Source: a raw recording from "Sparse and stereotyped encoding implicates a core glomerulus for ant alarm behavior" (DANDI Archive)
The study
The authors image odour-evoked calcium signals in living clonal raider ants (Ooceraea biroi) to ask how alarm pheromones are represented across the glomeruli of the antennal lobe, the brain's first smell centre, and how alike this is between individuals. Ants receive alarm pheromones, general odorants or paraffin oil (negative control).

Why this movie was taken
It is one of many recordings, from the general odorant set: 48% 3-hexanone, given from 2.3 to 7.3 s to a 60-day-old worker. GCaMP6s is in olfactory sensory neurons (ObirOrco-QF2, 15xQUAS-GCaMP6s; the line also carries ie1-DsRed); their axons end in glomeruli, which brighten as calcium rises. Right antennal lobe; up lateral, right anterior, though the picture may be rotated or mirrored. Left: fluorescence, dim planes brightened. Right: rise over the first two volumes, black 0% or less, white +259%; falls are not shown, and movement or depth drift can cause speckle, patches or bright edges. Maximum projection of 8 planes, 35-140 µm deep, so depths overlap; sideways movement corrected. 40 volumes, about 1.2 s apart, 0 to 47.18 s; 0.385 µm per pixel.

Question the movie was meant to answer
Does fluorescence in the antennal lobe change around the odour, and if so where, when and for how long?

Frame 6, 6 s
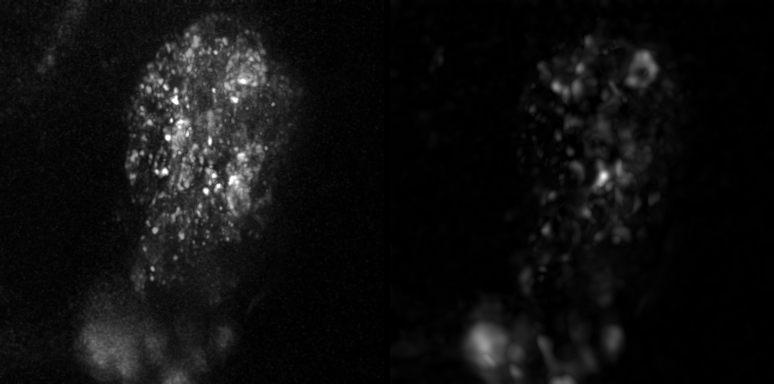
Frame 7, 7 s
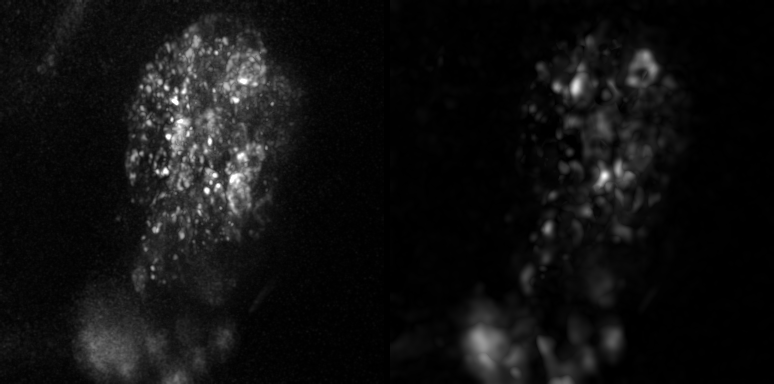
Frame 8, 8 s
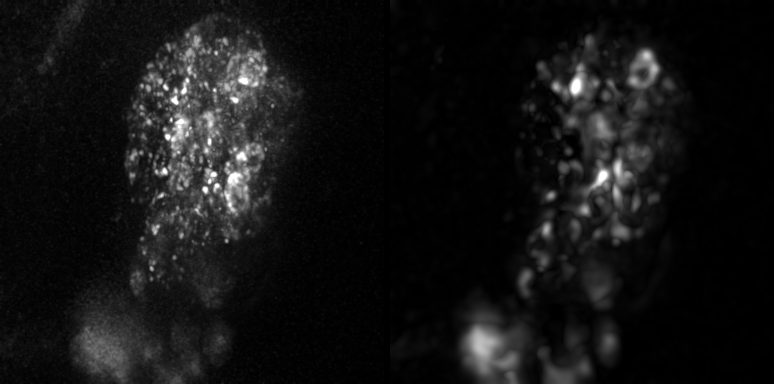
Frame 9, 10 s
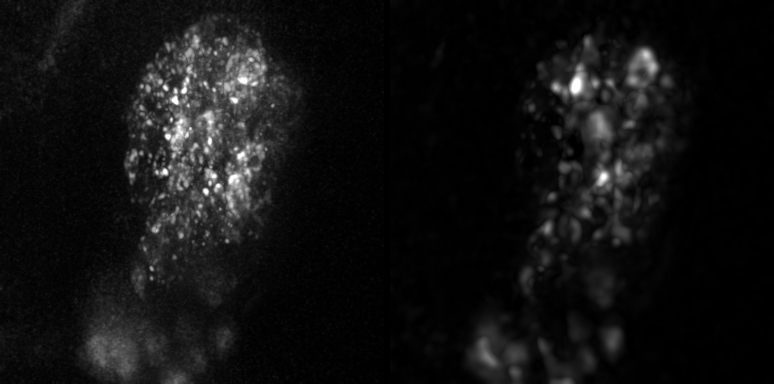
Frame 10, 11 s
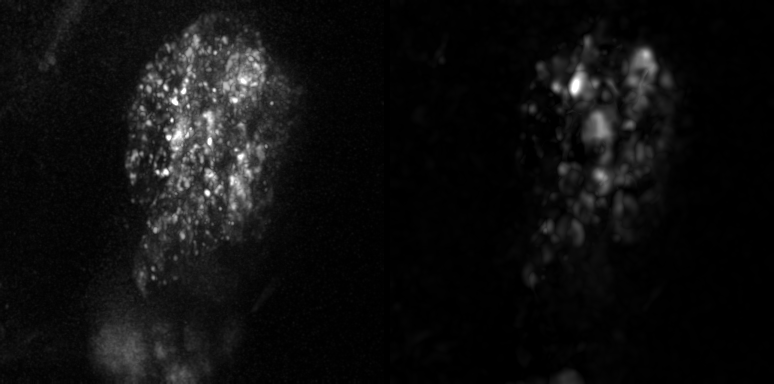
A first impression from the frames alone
A smooth central site peaks several seconds after odour offset, later than its neighbours, and declines very slowly. Seen: the central rise is weak at 6-7 s, grows while the elongated site is already bright, is strongest at about 11 s when movement-linked signal outside the lobe has nearly gone, then fades smoothly and is about halved by about 25 s. Known: GCaMP6s alone usually decays within a few seconds, and the notes cite a report of one glomerulus in old workers declining slowly after 3-hexanone (PMC11265976); this ant is 60 days old. Inference: this could be that glomerulus, or a receptor channel with prolonged firing or presynaptic calcium retention. Its smooth look also suggests deep or blurred tissue, so slow depth drift is not excluded.

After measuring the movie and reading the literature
Smooth central site fades slowly, not unusually late
In one recording, a glomerulus-sized patch in an ant's smell centre brightens to 3-hexanone and takes about half a minute to fade, but its peak is at an ordinary time, other patches fade even more slowly, slow signals also appear with other odours, and a similar slow fade is already published for this odour in old ants.

What could not be tested comes first. Separate depth planes, paraffin oil, young ants and odour concentration at the antenna were unavailable, so the cause of the slow decay is open. One control also went against a special reading: in the same ant's ethanol movie 22 of 22 detected sites, and in another ant's 4-methyl-3-heptanone movie 19 of 22, were still above half their peak ten seconds after nominal offset, against 12 of 22 here. Slow signals are thus not peculiar to this odour or site, and drift may feed them.

What is seen, in 1 site of 1 movie: odour receptor axons end in glomeruli, and one evenly brightening patch about 11 um across behaves as a responding glomerulus should. It rises during 3-hexanone, reaches 92% of maximum at frame 8, peaks at frame 10, falls to half by about 24 s and keeps 27% at the end. The peak is about 125%, against 29% at the matched place with ethanol. Every core pixel rises, the local pattern stays similar to about 24 s, and the trace ignores later movement. Late in the movie the pattern weakens and falling pixels increase, so the tail is less secure.

The claim of exceptional timing fails. The peak is a three-volume plateau and shifts to frame 9 with a smaller region. The elongated comparison site rises half a second earlier, less than one volume, and falls later; 6 of 22 sites fall more slowly than the centre. Twelve of 22 sites peak at frame 8, exactly when tissue outside the lobe jumps, so some neighbours' earliness may be movement. The companion study averages its peak over frames 9-14, so frame 10 is ordinary timing.

The repeat is not established. The same ant's second 3-hexanone movie peaks at frame 8 at the best-matched position, with poor matching and a lobe-wide sustained rise. The site was not matched in the two other ants.

The nearest known result that I opened, PMC11265976, reports slower decline of 3-hexanone responses in glomerulus PG_b of old ants. Prolonged calcium in receptor axons is also known in flies. I could not show that this patch is PG_b; what remains new is one unidentified site in one trial. Maximum projection, a two-volume baseline and skipped planes could change the tail and fine timing, but hardly the whole rise. The named source paper was not readable.

Best reading: an ordinary response to a strong odour with a slow tail of unresolved cause: lingering odour, cell or indicator kinetics, or drift.

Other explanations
1. Slow depth drift or focus change (about 15% as main cause; probably contributes to the tail). For: frame-to-baseline correlation drops from 0.995 to about 0.93 and does not recover; the local pattern decays and falling pixels grow late; all 22 ethanol ROIs have late half-fall with gradual rises. Against as main cause: the uniform core rise, its recovery while global correlation stays flat, no coupling to later movement.
2. Slow odour clearance at the antenna (30-40% as a contributor, overlaps with the best explanation). For: 48% vial, no odour measurement in the passages read. Against as sole cause: half-falls in one movie range from 10.9 s to never, though saturation could spread one shared decay.
3. PG_b of PMC11265976 (about 10%). For: odour, dose and age match. Untested: position and depth; 6 other ROIs here are slower.
4. Special prolonged firing or presynaptic calcium retention (about 8%). No test made here separates it from 1-3; the control-odour counts are against an odour-specific reading.
These are not exclusive, so they do not sum to one.

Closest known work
PMC11265976 (opened; passages, Methods, captions): nearest. Same species, transgenic line, odour, dose and 60-day age class; reports slower decline after 3-hexanone in PG_b of old vs young ants. Differs: this site is not identified as PG_b and there is no young comparison. What is left as new is only a single-trial, unidentified central site with such a decay.
PMC5960692 (opened; passages only): Drosophila receptor axons show on, off and prolonged calcium responses under PID-checked near-rectangular pulses. Same: receptor-axon calcium outlasting the stimulus. Differs: species, GCaMP1.3, 10 s stimuli; most glomeruli fell rapidly and reached baseline within 20 s of recording.
PMC3499765 (not opened; search abstract only): receptor type shapes Drosophila OSN dynamics; a lead only.

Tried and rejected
Correction to my first draft: ROIs peaking at f8 are 12 of 22, not 14, and the slow sites seen with ethanol and 4-methyl-3-heptanone were under-reported.
Movement as cause of the central trace: no support in the later phase (beta 0.00, r 0.01). Regressing out the outside signal did not move the f8 peaks of other ROIs either, but it was fitted after f11 and cannot remove the f8 event fully.
Repeat in the same ant: global alignment r 0.84, local r 0.35, in-movie shifts to about 4 px and lobe-wide sustained rise; unreadable for timing.
Ethanol as a clean negative: rejected; the site is low (29%) but not flat, and the rest of the lobe is slow.
Clipping: brighter sites reach 248-255, the central site does not (123-140). Bleaching: whole-lobe left-panel mean ends about 3% below start (display units, includes response), too small to explain the fall.
Processing: maximum projection could merge two depths or let a different plane win late, and 8 of 33 planes could miss the true centre; a two-volume baseline makes drift look like a plateau. These could alter the tail and the f8-f10 order. They are unlikely to create the whole 125% rise, which is also in raw fluorescence, itself a projection.

